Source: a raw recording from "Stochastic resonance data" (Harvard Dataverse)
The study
The authors isolated sinoatrial node (heart pacemaker) cells from rabbits, held them under perforated-patch current clamp, injected sine-wave or white-noise currents of different amplitudes and imaged calcium, to examine the role of stochastic resonance in these cells.

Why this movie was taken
It is one of forty calcium imaging recordings comparing a cell before and during noise; it was not chosen for what it shows and may be uneventful. Some recordings may be repeat trials on one cell. No drug is listed. Top panel: calcium indicator fluorescence (dye not recorded), grey, fixed contrast. Bottom panel: the same field as smoothed dF/F, black 0 to white 1.27, relative values only; movement or focus shifts also show here. Other cells or debris may be in view. There are 500 frames, 40 ms each, 0 to 20 s; each averages 16 camera frames (400 per second, inferred), binned 2x2. Frames 1-250 (0-10 s) have no stimulus; in frames 251-500 (10-20 s) 50 pA white-noise current is injected through the patch pipette. Before-noise and during-noise files were joined at 10 s. The stack may have been filtered in time; straight horizontal steps or fine grids are probably camera artefacts. Voltage is not shown; pixel size is unknown.

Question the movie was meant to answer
Does the cell's calcium activity differ between the period without noise and the period with noise, and if so, how?

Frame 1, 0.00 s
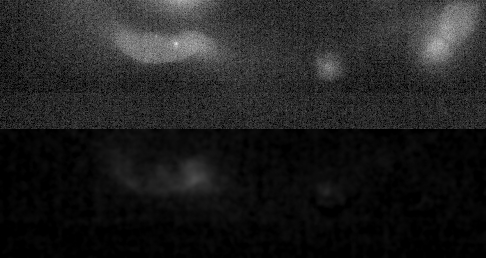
The curved, elongated cell is probably the patched sinoatrial node pacemaker; the elongated body at the field's edge and the small round one may be other cells or debris. In such cells, other work shows two coupled oscillators: membrane currents, including the funny current and L- and T-type calcium currents, and the sarcoplasmic reticulum, which is refilled by SERCA and leaks calcium through ryanodine receptors as local releases late in diastole. The sodium-calcium exchanger extrudes that calcium, carrying inward current that helps bring the membrane to threshold; the action potential then triggers a cell-wide transient. A cell resting just below threshold may release calcium locally without firing, and the experiment asks whether 50 pA of noise, from 10 s, changes its calcium activity, for instance by carrying it over threshold.

Before any injected current, the cell holds modestly raised calcium, far below the top of the dF/F scale and unevenly spread: strongest toward one end, weak along the rest of the body. This fits a local release or the uneven tail of an earlier transient, and one frame cannot separate them; slight movement could also contribute. The neighbouring elongated body shows almost no dF/F, so the signal is not shared across the field.

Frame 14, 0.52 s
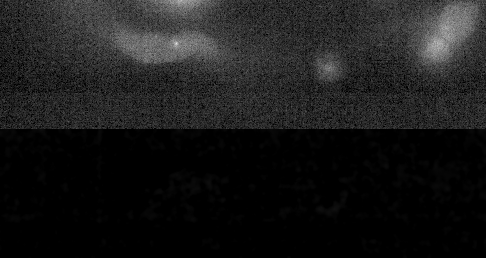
The pacemaker cell fires a full beat with no injected current: calcium rises along its whole body within 80 ms, reaching the top of the dF/F scale at 0.08 s. An action potential probably opened L-type channels nearly synchronously along the membrane, and the entering calcium triggered ryanodine-receptor release. The weak, end-biased signal at 0.00 s preceded this, so it fits late diastolic release or the start of the upstroke better than an earlier transient's tail; temporal filtering could blur the two.

Calcium falls to roughly half by 0.16 s, is faint at 0.24 s and near baseline by 0.36 s, as expected if SERCA refills the store while sodium-calcium exchange extrudes the rest. The signal also fills a blurred extension and a thin process reaching toward the far elongated body, probably out-of-focus parts of this cell, or a coupled neighbour. That elongated body does not join in. By 0.52 s the cell is quiet in diastole, with no local release above flicker.

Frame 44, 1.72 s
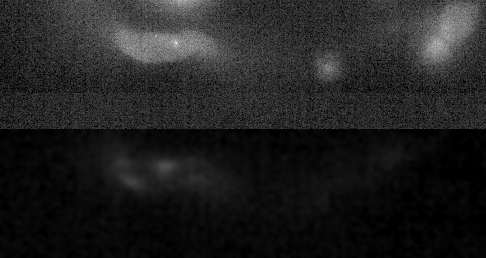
The pacemaker cell keeps beating on its own: it fires two full beats, with upstrokes near 0.61 and 1.17 s, and starts a third by 1.72 s. Each transient fills the body and the thin process within about 80 ms, consistent with a shared action potential, while the far elongated body stays out. The second is already high at 1.20 s, strongest at the two ends; it is faint by 1.40 s and near baseline by 1.44 s, so clearance by SERCA and the exchanger is about as fast as after the first beat.

Faint patches confined to parts of the body precede both new upstrokes, at 0.56 s in the half with the bright speck and at 1.12 s near the two ends. At 1.72 s calcium returns as discrete patches, one at mid-body and one toward an end, over a weak rise along the cell and process. The patches fit ryanodine-receptor clusters releasing late in diastole, but the accompanying weak rise suggests that the action potential has already begun, and a 40 ms average cannot order the two.

The cycles last about 0.60, 0.56 and 0.56 s, a first no-noise baseline.

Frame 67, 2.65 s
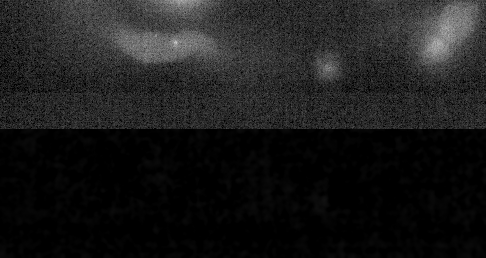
The pacemaker cell completes the beat begun at 1.72 s and fires another, and this time local calcium release comes visibly before the cell-wide upstroke. After a quiet diastole, two patches appear at 2.24 s near the mid-body and end sites seen at 1.72 s, and by 2.28 s the mid-body one is clearly stronger while the process stays almost silent. They are two to several times the diastolic flicker and return to the same places, so they probably mark recurring ryanodine-receptor release sites. Calcium then rises weakly along the body and process by 2.32 s and is at its peak by 2.36–2.40 s. This order fits late-diastolic release, whose sodium-calcium exchange current could help reach threshold, but without voltage the movie cannot show that it drives the beat.

Calcium is already falling at 2.44 s, faint by 2.53–2.57 s and at baseline by 2.65 s, matching earlier clearance. The far elongated body still does not join in. The cycle is about 0.60 s, at the long end of the no-noise range so far.

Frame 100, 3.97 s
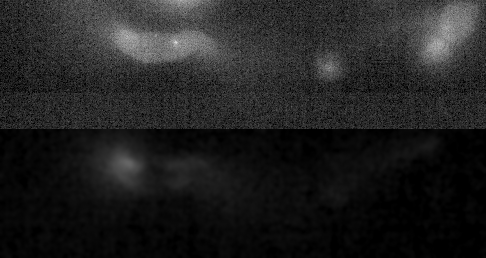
The pacemaker cell fires two more spontaneous beats, near 2.92 and 3.46 s, and is entering another at 3.97 s, each led by calcium release toward the same end of the body. At 2.85 s a compact patch appears in that end while the process is silent. At 3.45 s calcium is clearly raised there, several times above flicker, while the rest of the body and the process show very little; by 3.49–3.53 s the whole cell has joined in. Calcium then drops steeply, is faint by 3.65 s and near baseline by 3.77 s, so clearance is unchanged.

After a short quiet diastole, faint patches appear at 3.89 s and the end site grows by 3.97 s, with weaker release further along. The growth over about 80 ms supports late-diastolic ryanodine-receptor release, with this end probably a dominant site where the store is fuller or the receptors more excitable. The weak rise in the process at 3.97 s means an action potential may already be starting, so calcium alone cannot establish cause.

The cycles shorten slightly, from about 0.59 to 0.54 and 0.52 s, so the cell shows modest beat-to-beat variability without noise.

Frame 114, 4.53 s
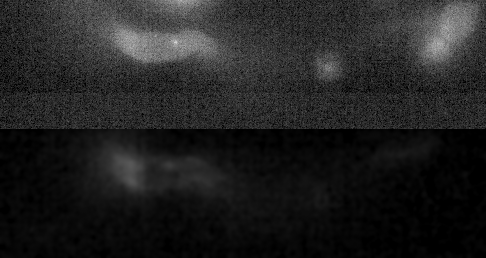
The pacemaker cell completes its beat and then begins another, still without injected current. The end-biased release at 3.97 s gives way by 4.05 s to strong calcium along the whole body and process, as expected if an action potential recruits ryanodine receptors throughout the cell. This beat is somewhat weaker than the one before it, peaking near 0.87 against 1.06 dF/F, so the amount of calcium released varies from beat to beat. Calcium is faint by 4.17 s and almost gone by 4.25 s, so clearance by SERCA and the exchanger probably remains brisk. The far elongated body again stays out.

Diastole is quiet through 4.45 s. At 4.49 s the cell releases calcium at two places, the usual end and the half with the bright speck, while the process is silent; by 4.53 s the usual end is strongest and the rest of the body and the process are rising, so the upstroke has probably begun. Two sites releasing before one beat fits separate ryanodine-receptor clusters, with the end as a favoured site.

The cycle is about 0.56 s, so the no-noise rhythm remains fairly regular.

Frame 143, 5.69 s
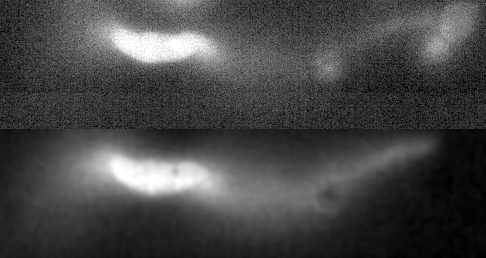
The pacemaker cell keeps beating without injected current, and the site of its diastolic calcium release now changes from beat to beat. A compact release at the usual end at 5.05 s, with the process silent, precedes the upstroke near 5.10 s; that beat clears to near baseline by 5.37 s. At 5.61 s a patch rises instead just beyond the fixed bright speck, away from the usual end and again with the process quiet, and the next upstroke follows near 5.65 s. Both patches fit late-diastolic ryanodine-receptor release, so no single end always leads.

Beat strength also alternates: successive transients from 3.97 s peak near 0.87, 1.07, 0.82 and 1.09 dF/F, a pattern like calcium alternans. In other cardiac cells such alternation can come from alternating store load or from slow ryanodine-receptor recovery (PMC3563653). The blurred extension does the opposite, weaker at 5.69 s, when the body is strong, than at 5.17 s, when the body is weak. The extension and body therefore probably differ in release, not in clearance, although contraction and defocus can distort these out-of-focus levels.

Two cycles from 4.53 s average about 0.56 s, so the no-noise rhythm holds.

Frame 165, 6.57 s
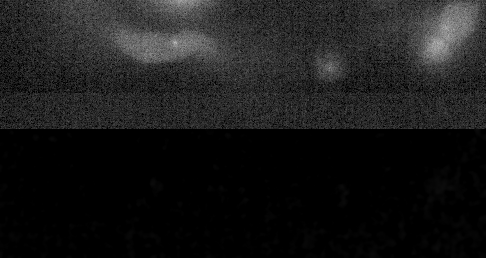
The pacemaker cell fires another spontaneous beat and returns to a quiet diastole, still without injected current. Before the upstroke, calcium rises faintly at 6.09–6.13 s just beyond the fixed bright speck, with a trace at the usual end, while the process stays quiet. The first site repeats the 5.61 s release, so this cell probably has several ryanodine-receptor clusters that recover in time to release late in diastole, though both patches are small.

By 6.17 s calcium rises weakly along the body and process, slightly stronger at the margin than in the interior. Early entry and release beneath the membrane could explain this, as rabbit sinoatrial cells have few T-tubules; a slow-responding nucleus could too. The beat is cell-wide by 6.21 s and nearly cleared by 6.45 s. It is weak, peaking near 0.84 dF/F after the strong 5.69 s beat, so the strong-weak alternation continues with almost unchanged timing. The extension is again relatively bright in this weak beat and then falls along with the body, so it does not clear calcium clearly later.

The cycle is about 0.53 s, within the no-noise range.

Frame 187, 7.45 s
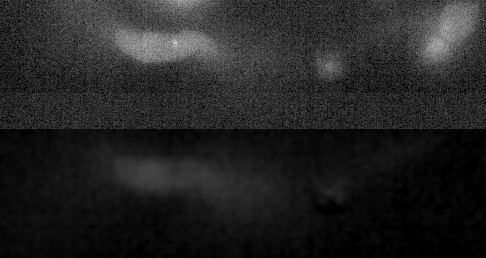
The pacemaker cell fires two spontaneous beats, near 6.74 and 7.26 s, each after local calcium release. At 6.69 s a compact patch rises near the end away from the bright speck with almost nothing in the process, and the cell-wide upstroke follows within about 40 ms. That transient has faded by 7.01 s, and the body is at baseline by 7.05 s. A small patch then appears at 7.13 s at the same end but is almost gone by 7.17 s; at 7.21 s a broader patch rises at the opposite end, beside the blurred extension. The 7.13 s release therefore probably ended locally, without spreading as a wave, as expected if neighbouring ryanodine receptors were still recovering or their store was incompletely refilled.

By 7.25 s calcium rises weakly in both halves and the process, with a dimmer interior, which supports early release near the membrane. The whole cell is bright at 7.29–7.33 s and faint by 7.45 s, and the extension fades with it. The two beats are nearly equal in strength, so the alternation has weakened here.

The two cycles are about 0.56 and 0.52 s: the no-noise rhythm holds.

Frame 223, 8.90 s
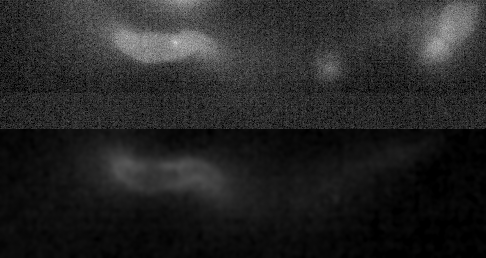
The pacemaker cell fires two beats, near 7.82 and 8.34 s, and begins a third, in which calcium rises first around its margin. At 8.90 s a weak rise outlines both long edges and the ends, with a dimmer interior, while the process also brightens faintly. An action potential has therefore probably started, with L-type entry and ryanodine-receptor release beneath the membrane leading, and calcium spreading inward later; by the peak the interior is the brighter part. Movement alone would more likely brighten one edge and darken the other. During the previous beat the ends still lead at 8.38 s, the body is nearly even by 8.46 s, and calcium is almost gone by 8.58 s, so clearance remains brisk.

Local release precedes all three upstrokes, but at different sites: mid-body at 7.74–7.78 s, the end beside the extension at 8.30 s, and faintly at the usual end at 8.86 s, after a quiet stretch from 8.66 to 8.82 s. The bright speck stays low in dF/F at the peak, so it is probably trapped dye rather than a release site.

The three cycles last about 0.57, 0.52 and 0.56 s, keeping the no-noise rhythm steady.

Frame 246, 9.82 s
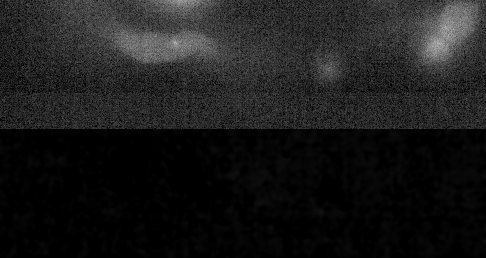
The pacemaker cell completes its last full beat in the no-noise period, preceded by a clear isolated calcium release. After a silent diastole at 9.30 s, calcium rises at 9.38 s along one edge of the mid-body, beside the bright speck, while the process stays silent. That patch is gone by 9.42 s, when two fainter ones appear toward the ends. The sites therefore probably fire independently, without a propagating wave. The main patch lies off the speck, which does not move at that moment, and matches a brighter stretch of margin at 8.90 s, so a cluster of ryanodine receptors near the membrane is much likelier than movement.

Calcium is rising, strongest at the usual end, by 9.46 s; the body and extension are bright by 9.50–9.54 s. Calcium is faint by 9.70 s and at baseline by 9.82 s. The cycle is about 0.57 s. The cell thus nears the noise period already firing regularly: its 17 no-noise cycles average 0.556 s with a spread (SD) of 0.025 s, about 4.5%, similar to the roughly 5% reported for freely beating isolated rabbit cells (PMC3695077). Noise can only modify this rhythm, not rescue a silent cell.

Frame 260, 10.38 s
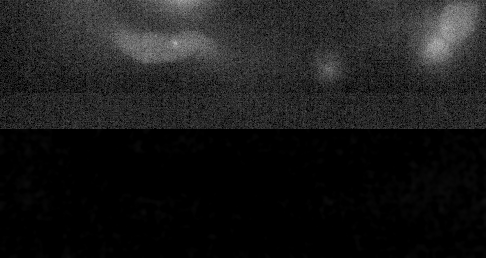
The pacemaker cell enters the noise period with a beat that was already being prepared. In the last no-noise diastole a small patch appears at 9.90 s near the end away from the bright speck, then grows and spreads through that half by 9.94–9.98 s while the process stays silent: late-diastolic release like that before earlier beats. By 10.02 s calcium is rising along the body and process. The cell is bright throughout by 10.06–10.10 s, faded by 10.18 s and essentially at baseline by 10.30 s, so clearance looks unchanged. The transient is on the weak side, about 0.89 dF/F in the body, and the extension and process respond less than in any earlier beat. One such beat could be the weak half of the cell's alternation or a changed action potential.

Noise cannot be credited with starting this beat. Two files meet at about 10 s, so the 9.90–9.98 s release may not belong to the 10.02 s upstroke, and the interval across the join is not a reliable cycle. By 10.38 s diastole is silent, without extra releases or a raised calcium level. The next few intervals will be the first fair test of rhythm under noise.

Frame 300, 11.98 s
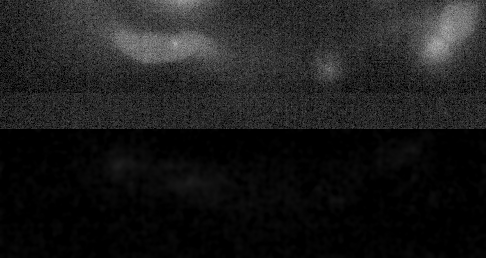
The pacemaker cell fires three cell-wide beats under noise, near 10.52, 11.06 and 11.56 s, and a further rise starts early. Their cycles are about 0.50, 0.55 and 0.50 s, at or just below the short edge of the no-noise range. Strength alternates sharply: the body peaks near 1.10, 0.85 and 1.05 dF/F, and the extension swings in step, brightest of the recording so far at 10.62 s and weak at 11.10 s. This looks like calcium alternans, now with body and extension together. Faint local patches precede the second and third upstrokes, at 10.94–11.02 and 11.54 s. Calcium is high at 11.62–11.66 s, faint by 11.78 s and at baseline by 11.90 s, so clearance is not visibly altered.

At 11.66–11.70 s the body's edge beside the speck darkens while the opposite end brightens beyond its resting outline. This suggests contraction lagging the calcium rise, so some peak brightness at the ends in strong beats may also be movement.

Calcium returns weakly at 11.98 s at that end, further along the body and in the process. If this is an upstroke, the cycle is only about 0.44 s. Injected current could hasten threshold, but one short interval could be chance, and a release that fails to become a beat remains possible.

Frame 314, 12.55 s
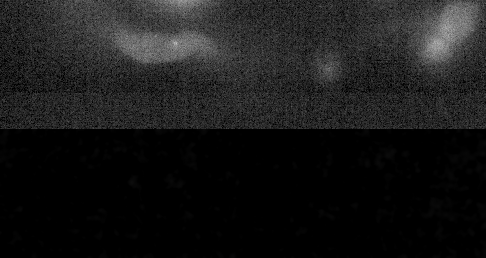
The early calcium rise at 11.98 s did become a full beat, so the pacemaker cell fired about 0.44 s after the previous upstroke, ahead of its 0.52–0.60 s no-noise rhythm. By 12.06 s calcium is raised along the body, extension and process, but the peak, near 0.76 dF/F, is lower than in any no-noise beat. After so short a diastole the store had probably refilled only partly, or some ryanodine receptors had not recovered; the strong-weak alternation may contribute. Calcium is faint by 12.18 s and near baseline by 12.26 s, so clearance looks unchanged.

The cell then releases calcium in small patches, at 12.42 s near one end and at 12.46 s beside the bright speck, close to the 9.38 s site, while the process stays silent. Both are gone by 12.55 s with no upstroke, as expected of ryanodine-receptor clusters whose release neither spreads nor promptly brings the cell to threshold. The releases come at about the usual time in the cycle, so the beat, rather than the store, seems to be late.

The cell is still quiet about 0.55 s after the last upstroke began, so this interval will be clearly longer than the one before. Noise may therefore be making beat timing more irregular rather than simply faster, but two intervals cannot establish that.

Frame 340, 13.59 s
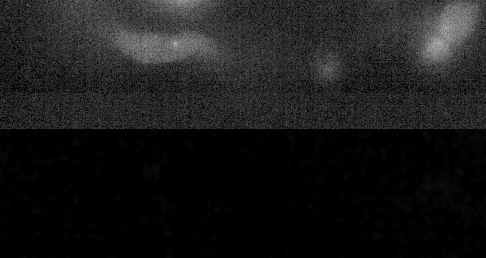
The pacemaker cell fires two beats under noise, the first after a clearly long wait. After the silent diastole at 12.55 s its upstroke comes near 12.67 s, about 0.67 s after the previous one and beyond the no-noise range; that transient is strong, near 0.98 dF/F. The next upstroke, near 13.19 s, closes an ordinary 0.52 s cycle.

Local release leads that second beat. At 13.11 s patches appear near both ends with the process silent, and at 13.15 s calcium rises in the half containing the bright speck and more weakly in the other half. This fits late-diastolic ryanodine-receptor release from several sites. By 13.19 s the opposite end is brightest and the process rises weakly, so an action potential has probably begun rather than a wave spreading from the first patch. Calcium is high throughout by 13.23–13.27 s but peaks lower, near 0.80 dF/F, so strong and weak beats still alternate. It is faint by 13.39 s and near baseline by 13.47 s, so clearance looks unchanged.

Cycles of 0.44, 0.67 and 0.52 s in a row average 0.54 s, matching the no-noise rate: noise may scatter beat timing without raising the mean rate. The cell is quiet at 13.59 s, 0.40 s after this upstroke.

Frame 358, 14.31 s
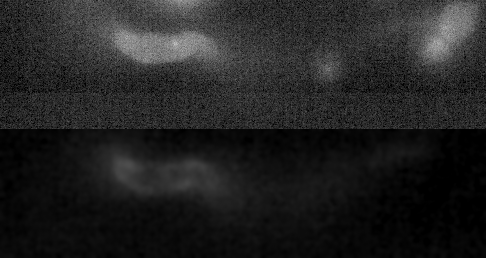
The pacemaker cell fires a beat near 13.68 s and begins a further one near 14.31 s, led by a relatively persistent local calcium release. A bright local patch in the speck half at 13.67 s, with the process almost silent, leads the first. Calcium is high throughout the body, extension and process at 13.75–13.79 s, falls steeply by 13.87 s and is near baseline by 13.99 s, so clearance is still brisk. Diastole is silent at 14.11 s.

At 14.19 s the cell releases calcium just beyond the bright speck, near the 5.61 and 6.13 s site. The patch persists at 14.23 s, joined by a fainter one in the other half, and both weaken by 14.27 s while the process stays quiet. This fits separate ryanodine-receptor clusters recovering late in diastole. By 14.31 s both margins and the process rise together, so an action potential has probably begun, about 0.12 s after the first release; whether the release helped trigger it cannot be told without voltage.

The two cycles are unequal, about 0.49 and 0.63 s, one shorter and one longer than any without noise, although their mean of 0.56 s matches the no-noise rate. Beat timing is therefore scattered, not simply accelerated.

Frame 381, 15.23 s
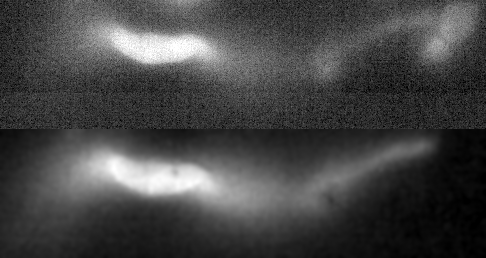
The pacemaker cell now fires two short cycles in a row. Upstrokes near 14.76 and 15.18 s follow the 14.31 s one by about 0.45 and 0.42 s, against 0.52–0.60 s without noise. Injected current may be hastening threshold, though spontaneous variability remains possible.

Faint calcium patches appear in the speck half at 14.71 s, with the process almost silent. At 15.11 s a compact patch appears in the opposite half, followed by broader faint ones in both halves at 15.15 s. These fit late-diastolic ryanodine-receptor releases at varying sites.

The 14.79 s beat is truly weak, the smallest of the recording so far: the body peaks near 0.66 dF/F, its whole transient is also small and brief, and the extension and process are weak with it. Incomplete store refilling or receptor recovery after the short diastole could explain this. Yet the next beat, after an even shorter cycle, reaches the top of the scale in places and peaks near 1.02 dF/F at 15.23 s, so cycle length alone does not set beat strength; the small release before it may have left more calcium in the store, as in strong-weak alternation. Calcium is faint by 14.91 s and gone by 15.03 s, so clearance stays brisk.

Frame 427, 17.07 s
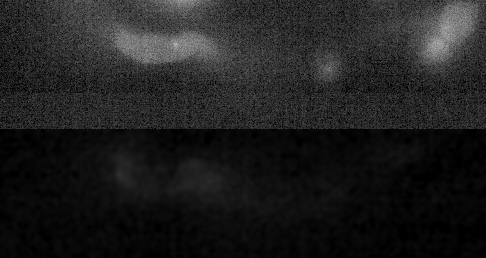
The pacemaker cell takes two long diastoles under noise, each with local calcium releases that do not promptly become a beat. After the 15.18 s upstroke the cell shows weak calcium at 15.55–15.63 s, strongest in the half away from the bright speck, and then falls silent until a new patch at 15.83 s and an upstroke near 15.85 s, a cycle of about 0.67 s. The next upstroke, near 16.39 s, comes after an ordinary 0.54 s. That transient is falling evenly at 16.55 s, faint by 16.63–16.67 s and near baseline by 16.75 s, so clearance remains brisk.

At 16.83–16.87 s the cell again releases calcium weakly in the half beyond the bright speck; as that fades, a compact spot appears near the opposite end at 16.95 s, and by 16.99 s the cell is silent. These signals fit separate ryanodine-receptor clusters releasing at about the usual point in the cycle, with an exchanger current too small to reach threshold, perhaps opposed by a hyperpolarizing swing of the noise.

At 17.07 s calcium returns in both halves with a trace in the process, probably an upstroke starting, about 0.69 s after the last. After the two short cycles, this favours more irregular timing over sustained acceleration.

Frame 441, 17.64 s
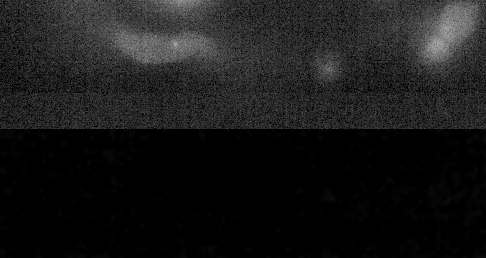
The calcium rise at 17.07 s becomes a full beat in the pacemaker cell. By 17.11–17.15 s calcium is high along the body, extension and process, near the top of the scale at the end away from the bright speck, so an action potential has probably recruited ryanodine receptors throughout. The preceding interval is about 0.69 s, longer than any cycle without noise. The transient is ordinary in the body, peaking near 0.92 dF/F, so the long diastole did not visibly overload the store; contraction, suggested by the darkened edge beside the speck, may exaggerate brightness at the ends.

Calcium is faint by 17.27 s and near baseline by 17.43 s, so clearance by SERCA and the exchanger shows no obvious change. The cell is silent at 17.56 and 17.64 s, without clear local release. About 0.56 s has passed since the upstroke, already as long as the average no-noise cycle, so another long interval is likely. Noise still appears to affect timing more than calcium removal.

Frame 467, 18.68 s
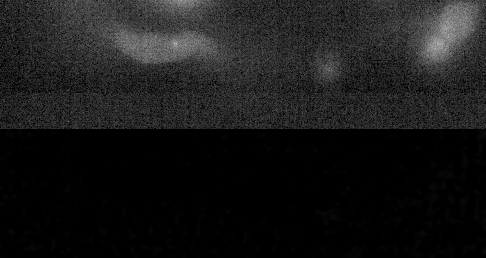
The pacemaker cell fires two beats under noise, the first late and the second on time. Its upstroke near 17.76 s comes about 0.68 s after the previous one, a second long cycle in a row, and the diastole before it stays silent, with no local release above flicker. The body peaks near 0.95 dF/F, so release is still robust.

The next upstroke, near 18.28 s, closes an ordinary 0.52 s cycle. A trace of calcium at 18.24 s in the half beyond the bright speck is no larger than flicker, so this beat too has no clear local forerunner, although brief or out-of-focus release could be missed. At 18.28 s the margins, ends and process rise together with a dimmer interior, so an action potential has probably begun, with calcium entry and release beneath the membrane leading.

Calcium is highest at 18.32–18.36 s but weaker than usual, near 0.76 dF/F. It is already low at 18.44 s and at baseline by 18.56 s, so clearance remains brisk. Two consecutive long cycles argue against a rule that short cycles must be followed by long ones. The cell is silent at 18.68 s, 0.40 s after this upstroke, so noise still shows no sustained acceleration.

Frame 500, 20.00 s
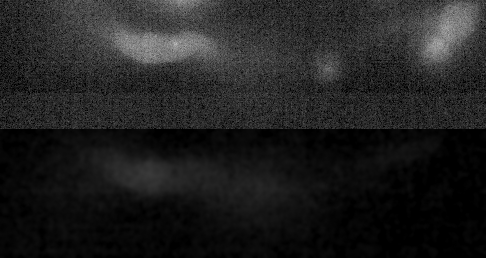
The pacemaker cell fires three more beats under noise, near 18.80, 19.25 and 19.78 s, and ends the recording as calcium falls. The cycles are about 0.52, 0.44 and 0.53 s, so one short cycle again sits between ordinary ones. The first two transients are modest, near 0.82 dF/F, without clear local release before them. After the second is cleared at 19.56 s, weak patches rise at 19.68 s near the end away from the bright speck and around the speck; only the second remains at 19.72 s, and at 19.76 s a compact, clearer one appears at the first end, with the process silent. They fit independent ryanodine-receptor clusters. By 19.80 s calcium is high throughout; it peaks near 19.84 s at about 0.99 dF/F and is faint by 20.00 s, so full-strength release and brisk clearance persist. Extra brightness beyond the resting end at 19.88 s probably includes contraction.

Overall, 50 pA noise leaves clearance and mean rate similar, but cycles spread from about 0.42 to 0.69 s, against 0.52 to 0.60 s without it, and some transients are weaker than any before noise. A single trial and the missing voltage keep the cause provisional.

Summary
The pacemaker cell beats spontaneously throughout. From other work, a membrane clock (funny current, L- and T-type channels) works with store calcium release: late-diastolic ryanodine-receptor releases feed exchanger current, and each action potential then triggers cell-wide release, cleared mainly by SERCA and the exchanger. Here, cell-wide transients clear within about 0.3–0.4 s. Small local releases, clearly above flicker and at changing sites, lead many beats (3.45, 5.05, 5.61, 9.38, 14.19 s), and early rises are often stronger at the margin (8.90, 14.31 s), probably beneath the membrane.

Without noise, 18 upstrokes come at nearly even intervals. During noise beating continues, with short cycles ending at 12.00, 14.76, 15.18 and 19.25 s and long ones ending at 12.67, 14.31, 15.85, 17.08 and 17.76 s. The cell was already firing, so noise could only modify its rhythm.

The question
Partly answered. In this cell, calcium activity differs mainly in timing. Seventeen intervals without noise average 0.556 s (SD 0.025, range 0.52–0.60); 18 from the 10.02 s beat average 0.542 s (SD 0.089, range 0.42–0.69). Variability thus rises from about 4.5%, near the 5% reported for undisturbed rabbit cells (PMC3695077), to about 16%, with mean rate unchanged. Clearance is unchanged. Peaks are slightly lower on average (0.91 against 0.99 dF/F), and some beats (12.06, 14.79, 18.32 s) fall below any no-noise beat; slow drift could contribute to the mean difference. Local releases occupy a similar share of diastole, but their link to beats loosens. Without noise every upstroke after the first has one within about 0.13 s before it. Under noise some come 0.2–0.3 s early and die out (12.42, 15.59, 16.83 s), and several beats have none detectable. Other recordings from the dataset respond differently to 50 pA: a slower-beating one speeds up (604) and a silent one starts firing (577). One joined trial without voltage, repeats or a later noise-free period cannot prove causation or show stochastic resonance.

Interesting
1. Beat strength alternates, strong then weak, before noise (3.5–6.2 s) and in its first seconds (10.0–13.7 s). Before noise the extension tended to be strong when the body was weak; during noise they swing together. This resembles calcium alternans, from store load or receptor recovery, perhaps drawn into step by irregular cycles. Alternation is well supported, its cause is not; contraction and defocus could distort the out-of-focus parts. Cycle length does not predict strength. Measure store load with caffeine, block contraction, and record voltage.

2. Local releases that fail under noise come at about the usual time in the cycle, while the beat is late. The store clock may keep time while a hyperpolarizing swing holds the membrane below threshold. Low confidence from three examples. Align injected current and voltage with each release, repeat identical noise, and test ryanodine.

3. The process rises within a few milliseconds of the body at every beat, and blurred extensions lie at both ends of it, while the far elongated body stays out. Probably this is one long cell lying partly out of focus; a tightly coupled neighbour is possible and would add electrical load. Take a z-stack with a membrane dye, then test dye transfer and gap-junction block.

